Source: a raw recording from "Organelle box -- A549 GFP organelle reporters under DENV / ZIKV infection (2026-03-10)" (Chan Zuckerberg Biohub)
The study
Live human lung adenocarcinoma cells (A549), each well carrying one GFP-tagged organelle marker, were imaged in 3D every 6 h on a spinning-disk confocal, in two uninfected wells, one dengue-infected well and one Zika-infected well per marker.

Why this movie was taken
It is an uninfected control, one of 31 control fields with this marker (wells A2 and B2), for comparison with 16 dengue and 16 Zika fields. Left panel: GFP-tagged H2BC21, a histone marking chromatin, as a maximum projection that may not span the cells' whole depth. Right panel: label-free phase of the same field, one plane, reconstructed from brightfield. Scale 0.353 µm per pixel. Four frames, at 0, 6, 12 and 18 h after the first; cells can move, divide or detach unseen between them. Fluorescence is reduced in size and shown with fixed contrast and gamma 0.7, so the brightest parts can saturate. Bleaching, drift and focus are not corrected. Fields of one well may overlap and are not independent replicates. Nobody chose this field for what it shows.

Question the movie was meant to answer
Without virus, what do the number, position, shape and chromatin signal of the nuclei, and the form of the cells in phase, look like over 18 h, as a baseline for the infected wells?

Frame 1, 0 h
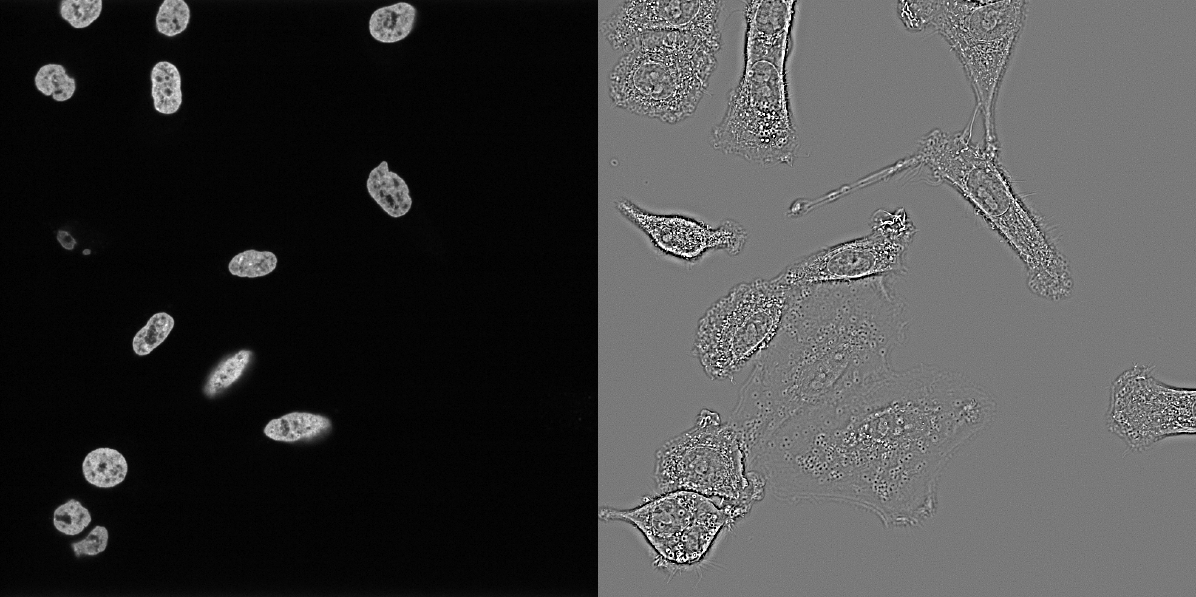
These A549 cells, a lung adenocarcinoma line, package their DNA around histones that include GFP-tagged H2BC21, so the signal maps chromatin. During interphase, chromatin fills the nucleus except where nucleoli and other chromatin-poor compartments exclude it; in mitosis it condenses into compact chromosomes and is shared between two daughters. The series asks how nuclei, division and cell form behave over 18 h without virus, the baseline for judging dengue or Zika effects.

At the start the cells are sparse and in interphase. Thirteen well-labelled nuclei, some cut by the field edge, are mostly smooth ovals with mottled chromatin, a brighter rim and dark gaps that are probably mostly nucleoli, and none shows condensed chromosomes. One nucleus carries a small bleb and others are indented, irregularities common in cancer lines. Cell form varies: some cells sit in small contacting groups, two are spread very thin and filled with vesicles, and one elongated cell extends a long, thin process from one end and a broad lobe from the other, so it is polarised, though one frame cannot tell which end leads. The two thin cells have elongated nuclei blurred at one end, probably extending beyond the projected depth. A compact spindle-shaped cell, the fourteenth labelled, shows only a small, faint chromatin signal and a separate speck: its nucleus may lie mostly outside that depth, express little reporter, or be damaged. Later frames may distinguish these.

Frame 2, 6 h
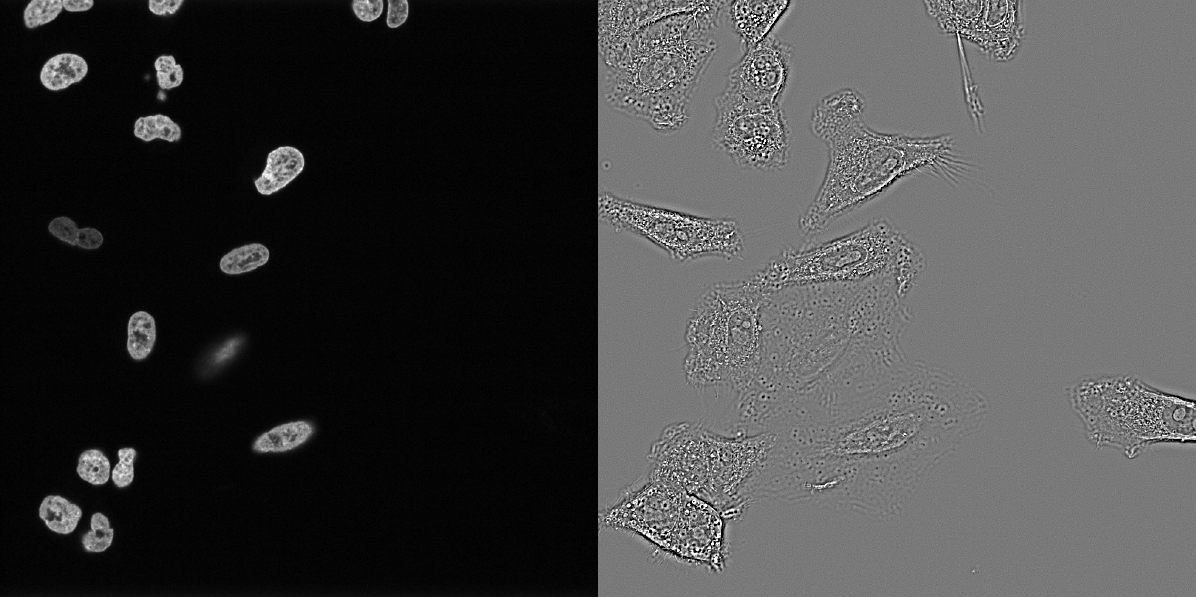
Some of these cells have probably divided unseen. Where single nuclei sat in the upper-left column and lower-left group, there are now pairs of smaller nuclei; in the column one nucleus of about 200 µm² has given way to two of roughly 130 and 150 µm². Pairs at the top edge, one at upper left and one at upper right, may be further cases, though migration could contribute. Labelled nuclei have risen from 14 to 18. All visible chromatin is decondensed, so any mitoses are over. Specks beside the column's upper nucleus are probably micronuclei or chromatin fragments, perhaps from chromosome missegregation.

The elongated cell has broken contact with its upper neighbour and carried its nucleus about 40 µm in the direction of its thin process, leaving probable retraction fibres on the opposite side. The process itself is gone, so the cell probably either drew itself along it or withdrew it as a broader front spread. Its nucleus is now notched on one side, perhaps by cytoskeletal force.

The faint spindle cell now shows a dim, two-lobed nucleus or touching pair, favouring low reporter and limited depth over damage. One thin cell's nucleus blurs while the cell remains spread, consistent with lying outside the imaged depth.

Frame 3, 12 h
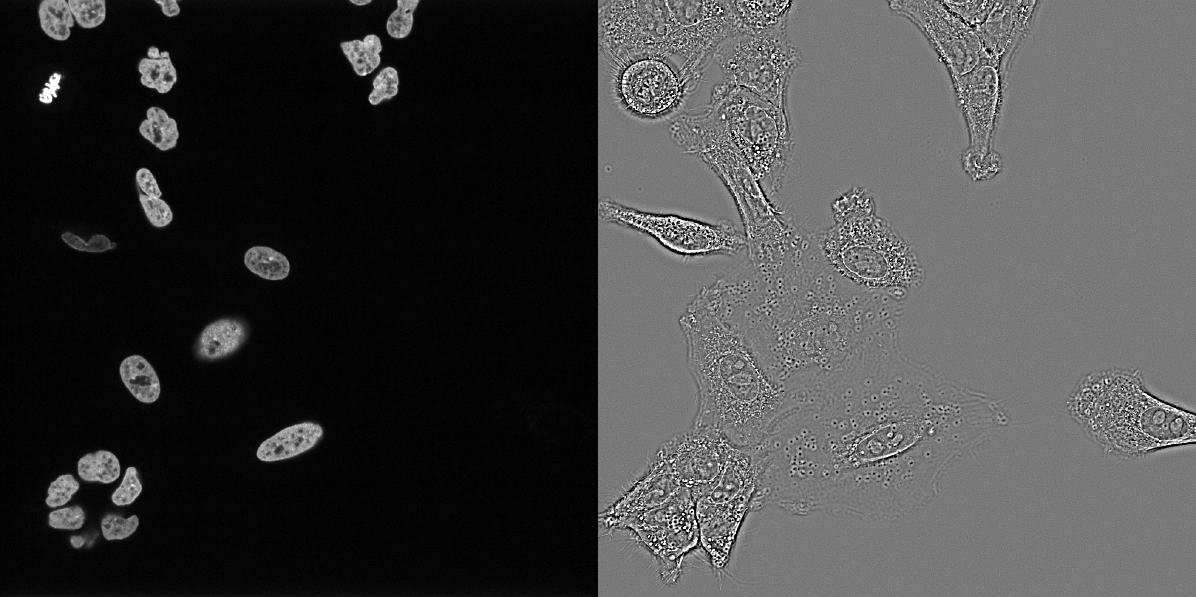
Division is now conspicuous, and one cell is caught in mitosis, the first directly visible here: in the upper-left group its chromosomes have compacted into a bright, lumpy bar and the cell has rounded up, fitting late prometaphase or metaphase. It is probably the cell whose large oval nucleus sat nearby at 6 h. Elsewhere divisions probably ran to completion unseen. In the lower-left group one large nucleus has given way to two smaller ones side by side, and part of a further nucleus, mostly outside the imaged depth, has appeared below them, making about six where there were four. The upper-right cells have advanced along their earlier long process and now show about four nuclei instead of two, the leading pair strongly lobed. Labelled nuclei total about 24, against 18 at 6 h, with some entry across the edge possible.

The column's two nuclei have enlarged, as daughters do in G1, supporting their earlier division, but both are lobed, and small bodies on the upper one suggest micronuclei or blebs. A touching nuclear pair occupies an elongated cell, or two, newly joined to this column; the former migrating cell may have moved here and divided, but its identity is lost across the gap.

The thin cell's blurred nucleus is resolved again, supporting a depth effect. The spindle cell's two-lobed nucleus is narrower but still dim, favouring low reporter expression. The right-edge cell has a nucleus plain in phase that stays dark within a barely detectable cytoplasmic haze, so it probably does not express H2BC21-GFP and fluorescence undercounts nuclei.

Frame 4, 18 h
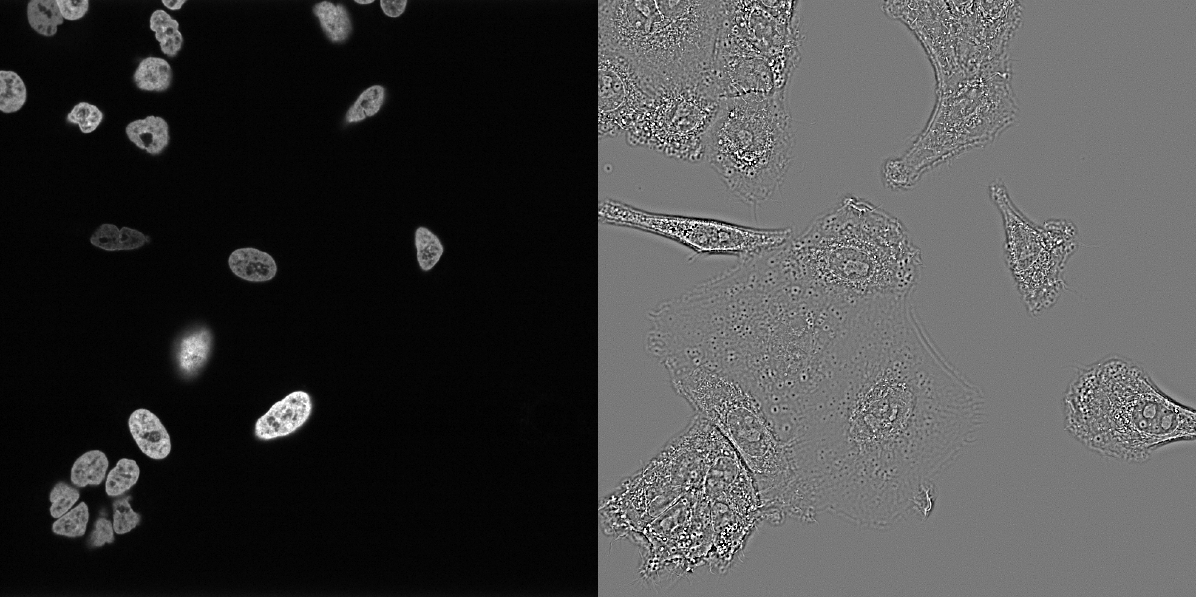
The rounded cell has probably finished mitosis unseen: its bright chromosome bar is gone, the cells there are flat, and two decondensed nuclei lie nearby. If these are its daughters, one is larger and smooth, although cut by the field edge, and the other small and lobed. Their visible projected histone signals are about equal, so the size difference is no sign of uneven segregation, and different rates of nuclear swelling would explain it as well. However, the larger could have entered from outside. No chromosomes are condensed now. About 24 nuclei are labelled, hardly changed since 12 h, so any gain from division was roughly balanced by losses from view.

The cells also remain motile. The nuclear pair that bridged the column to the thin cells is no longer there, and a solitary cell has appeared in open space, its origin unresolved. An oval-nucleus cell has moved its nucleus about 20 µm to press against the lower-left group, whose six nuclei are now packed together.

Typical interphase nuclei are about a fifth dimmer than at 12 h, yet two have brightened by about half: that oval nucleus and one thin cell's, which is slightly wider and no smaller. DNA replication with new histone could do this, but so could a change in height within the imaged depth. The other thin cell's nucleus blurs again, consistent with depth. The spindle nucleus stays dim and the right-edge nuclear region unlabelled, supporting stable expression differences.

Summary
A549 cells pack DNA around histones that include GFP-tagged H2BC21, so the reporter follows chromatin as cells grow, condense their chromosomes, divide and decondense again. At 0 h 14 labelled nuclei, one of them faint, were in interphase, mostly smooth ovals with chromatin-poor gaps that are probably nucleoli. By 6 h paired, smaller nuclei had appeared in the upper-left and lower-left groups, implying division between frames. An elongated cell had also detached from its neighbour and moved its nucleus about 40 µm.

At 12 h one rounded cell held a bright bar of condensed chromosomes, the only mitosis caught, while new nuclei in the lower-left and upper-right groups pointed to other divisions already finished. By 18 h the rounded cell had flattened, and two decondensed nuclei lay nearby, probably but not certainly its daughters. Labelled nuclei rose to 18, then to about 24 at both 12 and 18 h, through division and probably some entry from outside. The lower-left group grew from three nuclei to six while staying compact, and isolated cells kept changing shape and position. Two very thin, vesicle-filled cells stayed spread, each with one nucleus and no visible division.

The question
The movie answers partly. Without virus, labelled nuclei rose by roughly two thirds over 18 h, all of it by 12 h. Interphase chromatin stayed mottled and condensed only in the 12 h mitosis. Its typical signal fell by about a quarter from 0 to 18 h, and a fall also occurred in three other control fields from both wells, so modest dimming in infected wells need not mean chromatin loss; bleaching, focus and nuclear height are not separated. Nuclei ranged from smooth ovals to strongly lobed, with small satellite bodies at 6 and 12 h. Lobed nuclei also occur in those other controls, so irregular shape alone cannot indicate infection. Cells remained adherent and motile, without evident widespread death. Six-hour gaps hide divisions and identities, edge traffic confounds counts, nuclei outside the imaged depth blur, and at least one nucleus appears unlabelled. One field cannot set the normal range; the full set of control fields is needed.

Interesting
First, nuclei in the upper-left column became lobed, with micronucleus-like bodies, after a probable division (6 and 12 h). Lagging chromosomes are a known source of micronuclei (PMC7289584), so this could mean missegregation; blebbing is an alternative. Confidence is moderate. Imaging every few minutes, with centromere and lamin staining, would test it.

Second, two nuclei, one in a thin cell and one in an oval-nucleus neighbour, brightened by about half between 12 and 18 h while typical nuclei dimmed. They could be replicating DNA and adding histone, or lie better within the imaged depth. The thin cells' flat, vesicle-rich form might suggest senescence, but the absence of division does not single them out: the two oval-nucleus neighbours also kept one nucleus each throughout, and 18 h is too short to exclude slow cycling. Confidence is low. EdU labelling, p21 and senescence-associated β-galactosidase staining, and full-depth DNA quantification would separate these.

Third, the spindle cell's nucleus stayed dim throughout, and a right-edge nucleus plain in phase at 12 and 18 h lacked signal. Stable differences in reporter expression are likely, with moderate confidence; limited depth could contribute. Another control field also holds a dim nucleus, followed six hours later by two dim ones, as if daughters inherited the low level. A DNA dye with full-depth stacks, plus sorting and regrowing dim cells, would show whether chromatin is normal and the difference heritable.

